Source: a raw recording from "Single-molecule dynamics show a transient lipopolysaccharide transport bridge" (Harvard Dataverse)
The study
The authors label one subunit at a time (LptA, B, C, D or E) of the machine that carries LPS from the inner to the outer membrane, and film single molecules in bacteria (live Escherichia coli, inferred). Other recordings test altered LptC, an LptC-LptA fusion or LpxC inhibition.

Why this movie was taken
It is one of several untreated LptE recordings made at 0.1 s per frame for tracking; it was not picked for what it shows. Yellow to white is labelled LptE, an outer-membrane lipoprotein; tag and exact dye are unknown (the file name includes 'JF' and 'IPTG', unexplained in the record). Blue is cell bodies, from one inverted phase-contrast still taken about 23 s earlier and repeated in every frame, so it cannot show change and may be offset. TIRF lights only the cell side next to the coverslip. These are the first 150 of 500 frames, 0 to 15.2 s, no stimulus recorded; a 30.7 µm square at 0.080 µm per pixel, smoothed, static background subtracted, fixed contrast, no bleach or drift correction. Spots can vanish by bleaching, blinking or leaving the lit zone; some may be dye on the glass.

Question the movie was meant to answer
How do individual LptE molecules behave in untreated cells: where are they, do they move, and how far?

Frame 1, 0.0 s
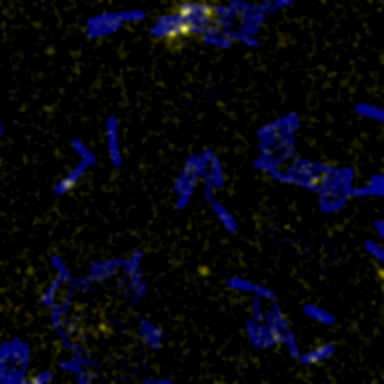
These E. coli cells build LPS at the inner membrane and must carry it across the periplasm to the outer leaflet of the outer membrane. In other work, the ATP-driven LptB2FG complex, with LptC, pulls LPS from the inner membrane and pushes it along a bridge of LptA to the outer-membrane translocon. There LptE, a lipid-anchored protein, sits as a plug inside the LptD barrel, helping it fold and insert LPS. The recording asks how far single LptE molecules travel. LptE bound in LptD should move little, because outer-membrane barrels are crowded and a bridge would tether them further; unpartnered LptE might roam more. Stillness alone would therefore not prove a bridge.

At the start, the cells lie as single rods, chains and packed microcolonies, and only a few carry clear LptE signal. One rod has a spot near its pole, another microcolony holds a compact spot, and the raft at the top edge has several much brighter foci in a haze, probably many molecules or overlapping cells. Sparse signal probably reflects few labelled or still-unbleached molecules near the coverslip, not absent LptE. A spot on bare glass between cells may be stray dye. Mobility cannot yet be judged from one frame.

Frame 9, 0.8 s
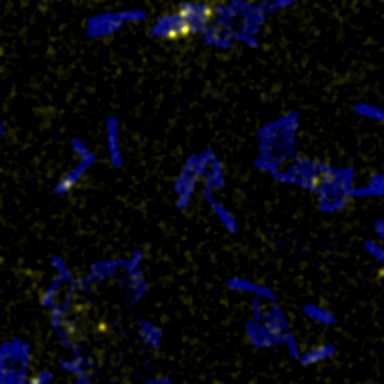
LptE molecules that stay lit are barely travelling: over 0.8 s, the polar spot in the single rod, the spot in the branched microcolony and three of the raft's four main foci hold position to within roughly 0.1 to 0.2 µm. A membrane protein diffusing freely at about 0.1 µm²/s, a typical inner-membrane rate, would cover about half a micrometre in that time. This confinement fits LptE seated in LptD within the crowded outer membrane, but does not show whether an LptA bridge is attached.

The raft's haze falls only about a tenth, while its outer lower focus brightens and stands out better. The haze probably mixes out-of-focus dye with blurred, faster molecules. Its remaining focus shifts slightly, but overlapping emitters make that unreliable. In the ring-shaped colony, one spot lights up for only 0.3 s, so blinking, bleaching or brief mobility are all possible. The spot on bare glass goes dark within one frame at 0.7 s, as one dye bleaching would. The fixed, flickering spot inside the ring lies off any clear cell outline and may also be stray dye.

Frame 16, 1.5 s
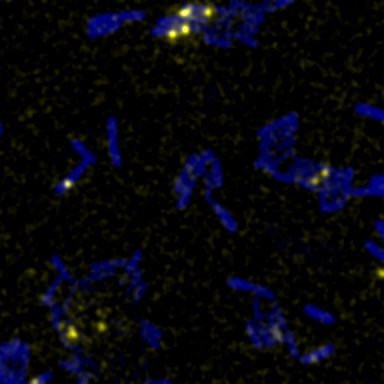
LptE stays confined where it can be followed: by 1.5 s the polar spot in the single rod and the raft's four main foci are still within about 0.1 to 0.2 µm of their places at 0.8 s, although their brightness fluctuates. Each extra stationary frame makes free diffusion less likely, and fits LptE held in LptD, but still cannot separate outer-membrane crowding from attachment to a bridge.

In the branched microcolony, a second LptE spot appears at 1.3 s, about 1 µm from the first, and persists to 1.5 s. Because both are lit together, this is not the first molecule jumping; more likely another dye recovered from blinking or its molecule entered the lit zone.

Along the ring colony's inner edge, patchy signal shifts and elongates, then brightens at 1.5 s. It could be mobile LptE, but several neighbouring emitters blinking in turn would look similar, and some may be stray dye because the outline there is faint.

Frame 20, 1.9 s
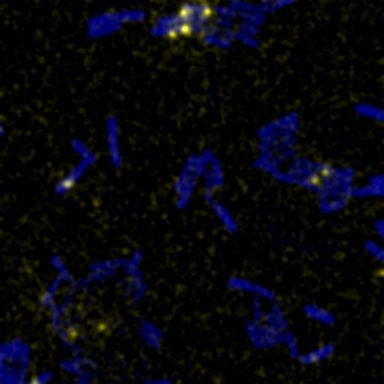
Most LptE that can be followed is still held in place. The single rod's polar spot and the raft's four foci keep their places, and so does the first site in the branched microcolony. That colony's second spot stays lit about 1 µm from the first through every frame, but its centre creeps by roughly 0.1 µm, close to the limit of what can be measured. The first site is a fixed LptE, probably a translocon; whether its neighbour is equally confined is not settled. Their relative brightness also reverses, which a change in dye output or height above the glass can do without sideways travel.

The signal along the ring colony's inner edge dims over 0.4 s while its centre stays within about 0.1 µm. That weakens the mobile-LptE reading of its earlier shift and favours several fixed emitters blinking or bleaching. The fading takes several frames, whereas one bleaching dye should drop in a single step. Since the outline there is faint, stray dye remains possible, as it does for the fixed spot inside the ring.

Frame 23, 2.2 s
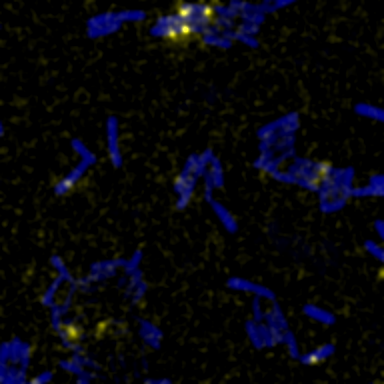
Most LptE remains confined, but one molecule may be moving. In the branched microcolony the second spot now lies about 0.25 µm from its 1.5 s position, while the first site, the single rod's spot and the raft's foci have not shifted. A drift of the stage or sample would have carried them all, so this is either an LptE creeping sideways or another emitter lighting close by. The two spots trade brightness and both are dimmer at 2.2 s, as blinking dyes or small changes in height within the TIRF zone would produce. The single rod's polar spot peaks at 2.0 s and then dims to 2.2 s without leaving its place.

In the short rod at the end of the lower chain, LptE signal brightens sharply by 2.2 s at nearly the same position, probably a dye recovering.

The ring colony's inner-edge signal brightens again in place, so its earlier fading was at least partly reversible rather than all bleaching. Whether it is LptE or stray dye remains unresolved.

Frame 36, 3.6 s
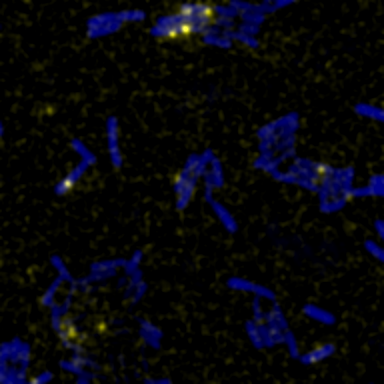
One LptE is travelling slowly while others stay still. In the branched microcolony the upper spot recovers after 2.2 s and by 3.5 s lies about 0.4 µm from its 1.5 s position, having shifted steadily in one direction. It remains compact, so it is more probably one LptE moving sideways than a fixed pair of emitters trading brightness. Its neighbour weakens in place. LptE in the single rod, by contrast, stays within about 0.1 µm of its site, which fits LptE lodged in LptD, with or without a bridge.

In the raft, one of the four foci drops sharply between 2.2 and 2.4 s and stays weak, while the other three hold position. No new focus appears beside it, so bleaching or a long dark state is more likely than travel.

In the arch-shaped colony, a spot on the limb opposite its outer-edge signal lights from about 2.5 to 3.0 s and fades in place. In the short rod, the spot dims, a second site about 1 µm along the cell brightens around 3.0 s, and the first then returns. Two blinking sites explain this better than one molecule shuttling.

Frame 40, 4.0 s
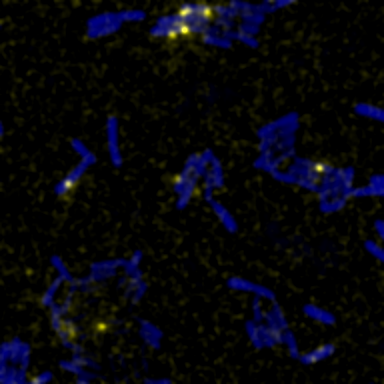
Most LptE remains confined, and the raft now shows that a dark site is not necessarily an empty one. Its weakest focus at 3.6 s, apparently the one that dropped earlier, is bright again by 3.9 s in nearly the same place. A long dark state therefore fits better than the permanent bleaching I allowed, although a second LptE lighting up within the same blurred spot is possible. The other three foci and the single rod's polar LptE hold position within about 0.1 µm.

In the branched microcolony, the moving LptE continues the same way. It creeps on to 3.9 s, then brightens at 4.0 s roughly 0.6 µm from its 1.5 s position. Each new position extends the earlier path, which a single neighbouring emitter switching on would not do. An LptE that travels this far is not anchored to one spot, but it may still be in LptD if that translocon can slide.

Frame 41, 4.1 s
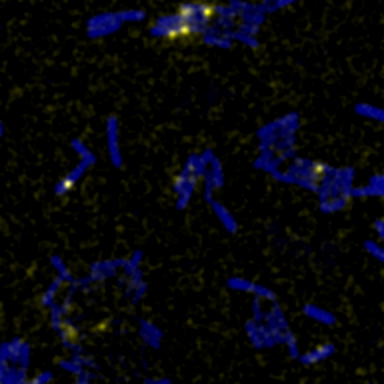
In this single 0.1 s step no LptE jumps. The single rod's polar LptE brightens at the same site, and the raft's four foci stay within about 0.1 µm, although one of the upper pair dims. Changes in dye output explain this without molecules leaving their sites.

In the branched microcolony, the moving LptE dims but keeps its place to within roughly 0.1 µm, still about 0.6 µm from where it was at 1.5 s. It has not sprung back, so the shift is lasting travel rather than jostling about one point. Such small steps adding up to a long path mean slow motion, well below a typical inner-membrane protein's pace.

At the outer edge of the central arch-shaped colony, a compact spot that has been lit in one place since about 2.2 s weakens without moving. Faint patches in the adjacent cell are near background, so blinking is the simplest reading.

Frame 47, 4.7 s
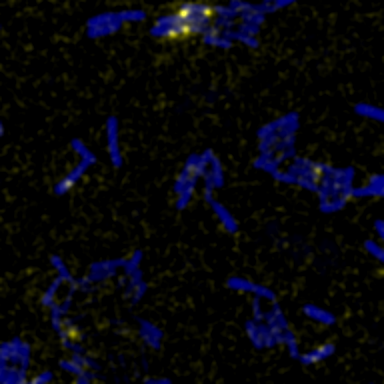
The travelling LptE pauses, and flickering dyes explain most of the other change. In the branched microcolony its position averages the same to within about 0.1 µm from 4.3 to 4.7 s, still some 0.65 µm from its 1.5 s place. Weak signal from the first site shows intermittently about 0.8 µm away, but fits of the two together leave the moving spot compact. Pausing between shifts would fit a molecule hindered by crowded outer-membrane proteins, though that cause is a guess.

The single rod's polar LptE dims and recovers repeatedly, then is weak at 4.7 s, but stays within about 0.1 µm of its site. In the raft, the upper focus that had dimmed brightens again where it was, so it had not left. This persistence fits LptE seated in LptD, bridged or not.

At the arch-shaped colony's outer edge, faint signal persists in place to 4.6 s, weakening my suggestion of a moving molecule there.

The fixed spot inside the ring fades after 4.5 s without a trail, consistent with blinking or bleaching of stray dye.

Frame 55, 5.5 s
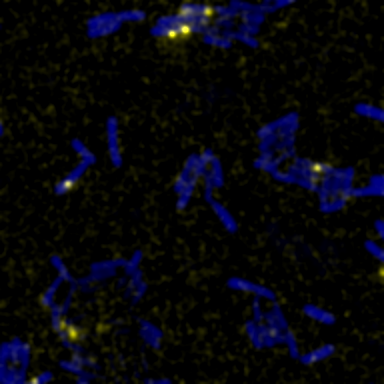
The travelling LptE moves on after its pause. In the branched microcolony it dims at 5.0 s, recovers as a compact spot, and by 5.5 s lies about 0.8 µm from its 1.5 s position, again further along the same path. The first site glows faintly where it always was, so the colony itself has not shifted. The single rod's polar LptE flickers in place.

In the raft, one of the upper pair of foci holds its place to 5.1 s, then fades over several frames to a weak haze by 5.5 s, while the other three keep their positions. Nothing new lights up beside it. A gradual loss suggests several dyes switching off or bleaching, and since another loss at a raft site was reversed earlier, this one may not be empty.

At the ring colony's inner edge, a second spot brightens about 1 µm from the first while both are lit, strengthening the case for several emitters. The spot inside the ring apparently relights from 5.0 s, so its earlier loss was probably blinking.

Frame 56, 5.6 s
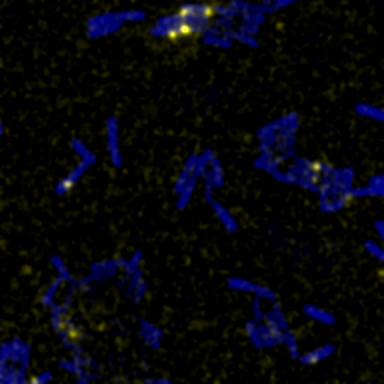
No LptE jumps in this 0.1 s step, and the raft gives the clearest result: the upper focus that had faded by 5.5 s is bright again within about 0.1 µm of its old place. The LptE there had not left or fully bleached; dyes returning from a dark state explain this best, though a different molecule lighting up within the same blurred spot is possible. The other three foci and the single rod's polar LptE keep their positions.

In the branched microcolony, the travelling LptE shifts by roughly another 0.1 µm the same way and is now about 0.9 µm from its 1.5 s position. The first site strengthens about 1.1 µm from it, so the moving spot and the fixed one are still lit together as separate molecules. Sites that darken and relight in place fit LptE held in LptD, with or without a bridge, but this one LptE is clearly less restrained.

The ring colony's two inner-edge spots dim without separating or approaching, consistent with fixed emitters, whether LptE or stray dye.

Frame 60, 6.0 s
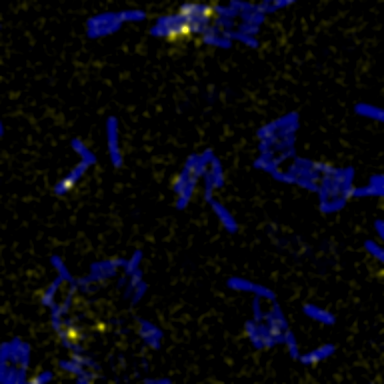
The travelling LptE goes dark. In the branched microcolony it weakens at 5.7 s and is near background from 5.8 s, after covering about 0.8 to 0.9 µm in a little over 4 s. So quick a loss, roughly two frames, suggests a single dye bleaching or blinking off, although LptE leaving the lit zone cannot be excluded. Its neighbour stays faint in place. The single rod's polar LptE stays bright and within about 0.1 µm, so a field-wide loss of focus does not explain the fading.

In the raft, the upper focus that returned at 5.6 s dims, rebounds at 5.9 s and weakens again, all in one place. This rapid cycling fits blinking at a confined LptE site, bridged or not.

One ring inner-edge spot brightens abruptly at 5.7 s while its neighbour fades by 6.0 s. Both were lit together, so this is not a jump. The spot inside the ring also brightens in place, showing that stray dye, if that is what it is, can mimic confined LptE.

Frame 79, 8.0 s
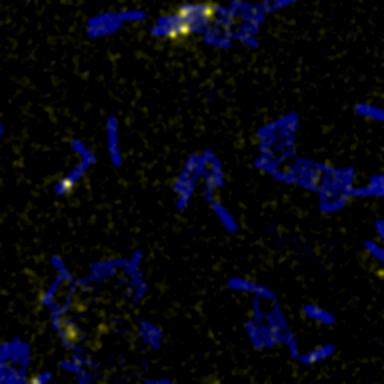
LptE remains confined over a further 2 s, long enough for a molecule diffusing freely at 0.1 µm²/s to travel about 0.9 µm. The single rod's polar LptE dims around 7.3 s and is bright again by 8.0 s, still within about 0.15 µm of its 6.0 s position. That is far slower than free membrane diffusion and fits LptE seated in LptD, though crowding alone could hold it without a bridge.

In the raft, the upper focus that was cycling regains strength by 8.0 s at the same site, and the other three stay put. LptE there is again dark rather than departed.

In the branched microcolony, no clear spot returns, which makes bleaching likelier than at 6.0 s, although a long dark state or loss from the lit zone remains possible.

The ring's inner-edge signal fades, partly rebounds at 7.7 s and dims again nearly in place, consistent with several blinking emitters. The spot inside the ring fades by 6.6 s without a trail and returns only faintly.

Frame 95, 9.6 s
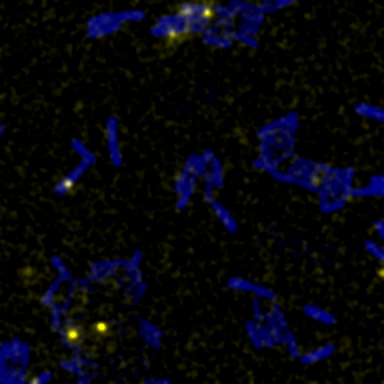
LptE in the single rod stays at its site through another 1.6 s, dimming around 8.8 s and recovering within about 0.1 µm. Free diffusion at 0.1 µm²/s would have carried it about 0.8 µm, so it is still confined, bridged or not.

In the raft, the inner focus of the lower pair stays bright to 9.3 s and is nearly gone by 9.6 s, with no new focus beside it. This faster loss suggests one or a few dyes switching off or bleaching, or LptE leaving the lit zone. Since other raft sites have relit, it may not be empty. The remaining foci hold their places, two of them dimmer.

The ring's inner-edge spot and the one inside the ring become compact and much brighter by 9.6 s, within roughly 0.1 to 0.2 µm of their 8.0 s positions. The raft fades meanwhile, so this is not a field-wide change. The inside spot was therefore dark, not bleached, but with no clear cell beneath it, its stillness may not report LptE.

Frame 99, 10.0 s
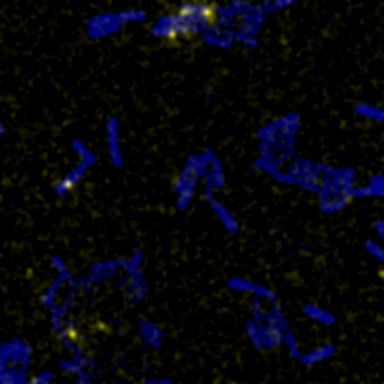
LptE stays confined while its light output changes. The single rod's polar LptE brightens to 9.9 s, then weakens at 10.0 s within about 0.1 µm of its site. The raft's three visible foci hold their places too. Its inner lower focus, lost by 9.6 s, has not relit, so bleaching, a longer dark state and loss from the lit zone all remain possible.

The spot inside the ring fades over about 0.3 s from 9.7 s without a trail, while the inner-edge spot stays bright until 9.9 s and only then dims. The separate timing argues against a shared loss of focus or illumination. A graded decline suggests several dyes in one spot, and whether either spot reports LptE is unresolved.

In the branched microcolony, a faint patch fades and another appears about 3 µm away by 9.9 s. That is too far for membrane diffusion in 0.1 s, so these are probably separate emitters or background, not a travelling LptE.

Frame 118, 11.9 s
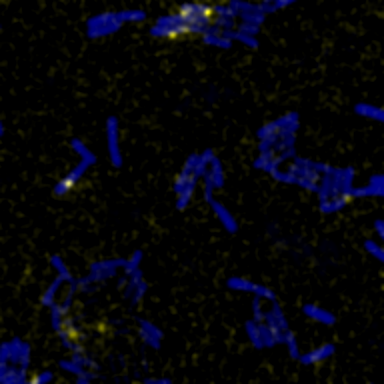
LptE in the single rod stays confined. Its polar spot dims around 11.0 s and is bright again by 11.9 s within about 0.1 µm, whereas free diffusion at 0.1 µm²/s would cover roughly 0.9 µm in this interval. Repeated partial dimming suggests that several dyes may share the site, so it may be a small LptE cluster rather than one molecule; bridged and unbridged LptD-LptE both remain possible.

The raft's three visible foci hold position. Weak signal near the lost inner lower focus at 11.9 s may be relighting, but it overlaps haze.

In the branched microcolony, faint signal beside the side rod becomes a small spot by 11.3 s and lasts to 11.9 s, making an emitter there likelier than the background I allowed.

The ring's inner-edge spot stays bright to 10.7 s, then weakens and becomes patchy; the inside spot dims to about half around 11.3 s and recovers in place. Blinking explains both, whether LptE or stray dye.

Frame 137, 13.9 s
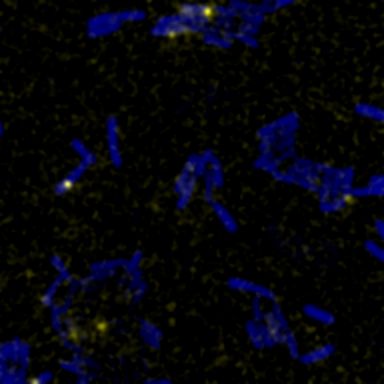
LptE stays confined for another 2 s, although each site's light output varies. The single rod's polar spot dims at 12.2 s, recovers by 12.5 s and is still within about 0.1 µm of its site at 13.9 s, where free diffusion at 0.1 µm²/s would cover about 0.9 µm. It moves no more than the off-cell spot inside the ring, probably fixed stray dye, and is almost as narrow, so any LptE motion is near the limit this movie can show. That fits LptE in LptD, bridged or not. If several molecules share the site, its steady centre could also hide small movements or exchange.

In the raft, the upper-left focus, already dim, falls to about half in one frame at 12.3 s and stays there, leaving only haze. A single step fits one LptE's dye bleaching or entering a long dark state. The outer lower focus flickers between about half and full brightness in place and never goes dark. The branched microcolony's spot flickers in place, and the ring's inner-edge signal stays weak and patchy without resolvable travel.

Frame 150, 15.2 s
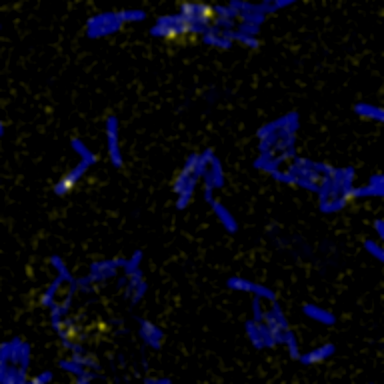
LptE in the single rod has now stayed at one site for 15.2 s, long enough for free diffusion at 0.1 µm²/s to carry a molecule about 2.5 µm, roughly the length of a cell. Its polar spot dims at 14.8 s and is bright again by 15.0 s within about 0.1 µm. LptE seated in LptD explains this best. Outer-membrane crowding and an LptA bridge would look alike here: in other work, even OmpA without its wall-binding domain shows no long-range diffusion (PMC3637615). Comparison with altered LptC could help separate them. The tally also favours still molecules, since fast ones blur into haze.

In the raft, the outer lower focus is dim at 13.9 s, then regains its usual brightness in place, while the bright upper focus holds position. The upper-left one stays lost in haze. The branched microcolony's spot remains weak and in place.

The spot inside the ring fades and relights in place, and another emitter on bare glass recurs from 14.5 s, reminders that stray dye can imitate confined LptE.

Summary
In other work, LptB2FG uses ATP to push LPS along an LptA bridge to LptD-LptE, which inserts it into the outer membrane. This movie reports only the position and light output of labelled LptE, not LPS flow. From 0 to 15.2 s, most LptE that could be followed stayed put. The single rod's spot near the pole dimmed and recovered repeatedly within about 0.1 µm of one site. The raft held four foci: one dimmed and relit repeatedly until a step down at 12.3 s, one was lost within about 0.2 s by 9.6 s, and two stayed distinct at 15.2 s. One LptE behaved differently. In the branched microcolony a compact spot crept about 0.8 µm between 1.4 and 5.7 s, pausing near 4.3 to 5.2 s, then went dark within about two frames, while its neighbour stayed fixed. LptE seated in LptD, in a crowded outer membrane, probably explains the stillness. A bridge could add to it but was not visible. Dye blinking and bleaching probably caused most of the changes in brightness.

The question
This movie answers partly. Clear LptE spots lie near one rod's pole and within some colonies, while many cells show none. Most persistent spots do not move: the rod's site scatters by only about 0.03 µm, no more than the spot inside the ring, which is probably stray dye, whereas free diffusion at 0.1 µm²/s would cover about 2.5 µm in 15.2 s. One LptE did travel, about 0.8 µm in 4.3 s, equivalent to roughly 0.01 to 0.04 µm²/s. In an LptC recording from the same study, filmed at the same rate, more than half of the tracks shifted over 0.2 µm within 0.8 s, while no LptD track did, so travel at inner-membrane rates can be seen here and LptE behaves like LptD. However, single molecules were not proven, fast ones would blur out, and one mover among so few spots cannot give a mobile fraction or separate bridged from unbridged LptE.

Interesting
First, the travelling LptE shows that not every molecule is pinned. It stayed as compact as one emitter, followed one general direction and was still far from its start when it went dark, so neighbours lighting in turn are an unlikely explanation. It could be LptE not yet in LptD, or a translocon free to slide. I am fairly confident of the travel and not of its cause. Two-colour LptD-LptE tracking would distinguish these, and altered LptC would test whether losing the bridge makes movers commoner.

Second, the rod's site near the pole is stiller than some barrels: FepA roams a patch about 0.18 µm in radius in other work (PMC5147803), and motion that wide would have broadened this spot more than is seen. A bridge, a small LptE cluster or old, slowly mixing outer membrane could hold it. My confidence is moderate for persistence and low for clustering, since a single dye can flicker. Bleaching-step counts, pole-age lineages and fixed cells as a stillness control would test this.

Third, the raft is far brighter than most cells. Uneven LptE expression could explain this, as could dye uptake through damaged envelopes or overlapping cells. I am confident of the difference but not its cause. An untagged, dye-treated control with a viability stain, plus LptE levels measured cell by cell, would test it.

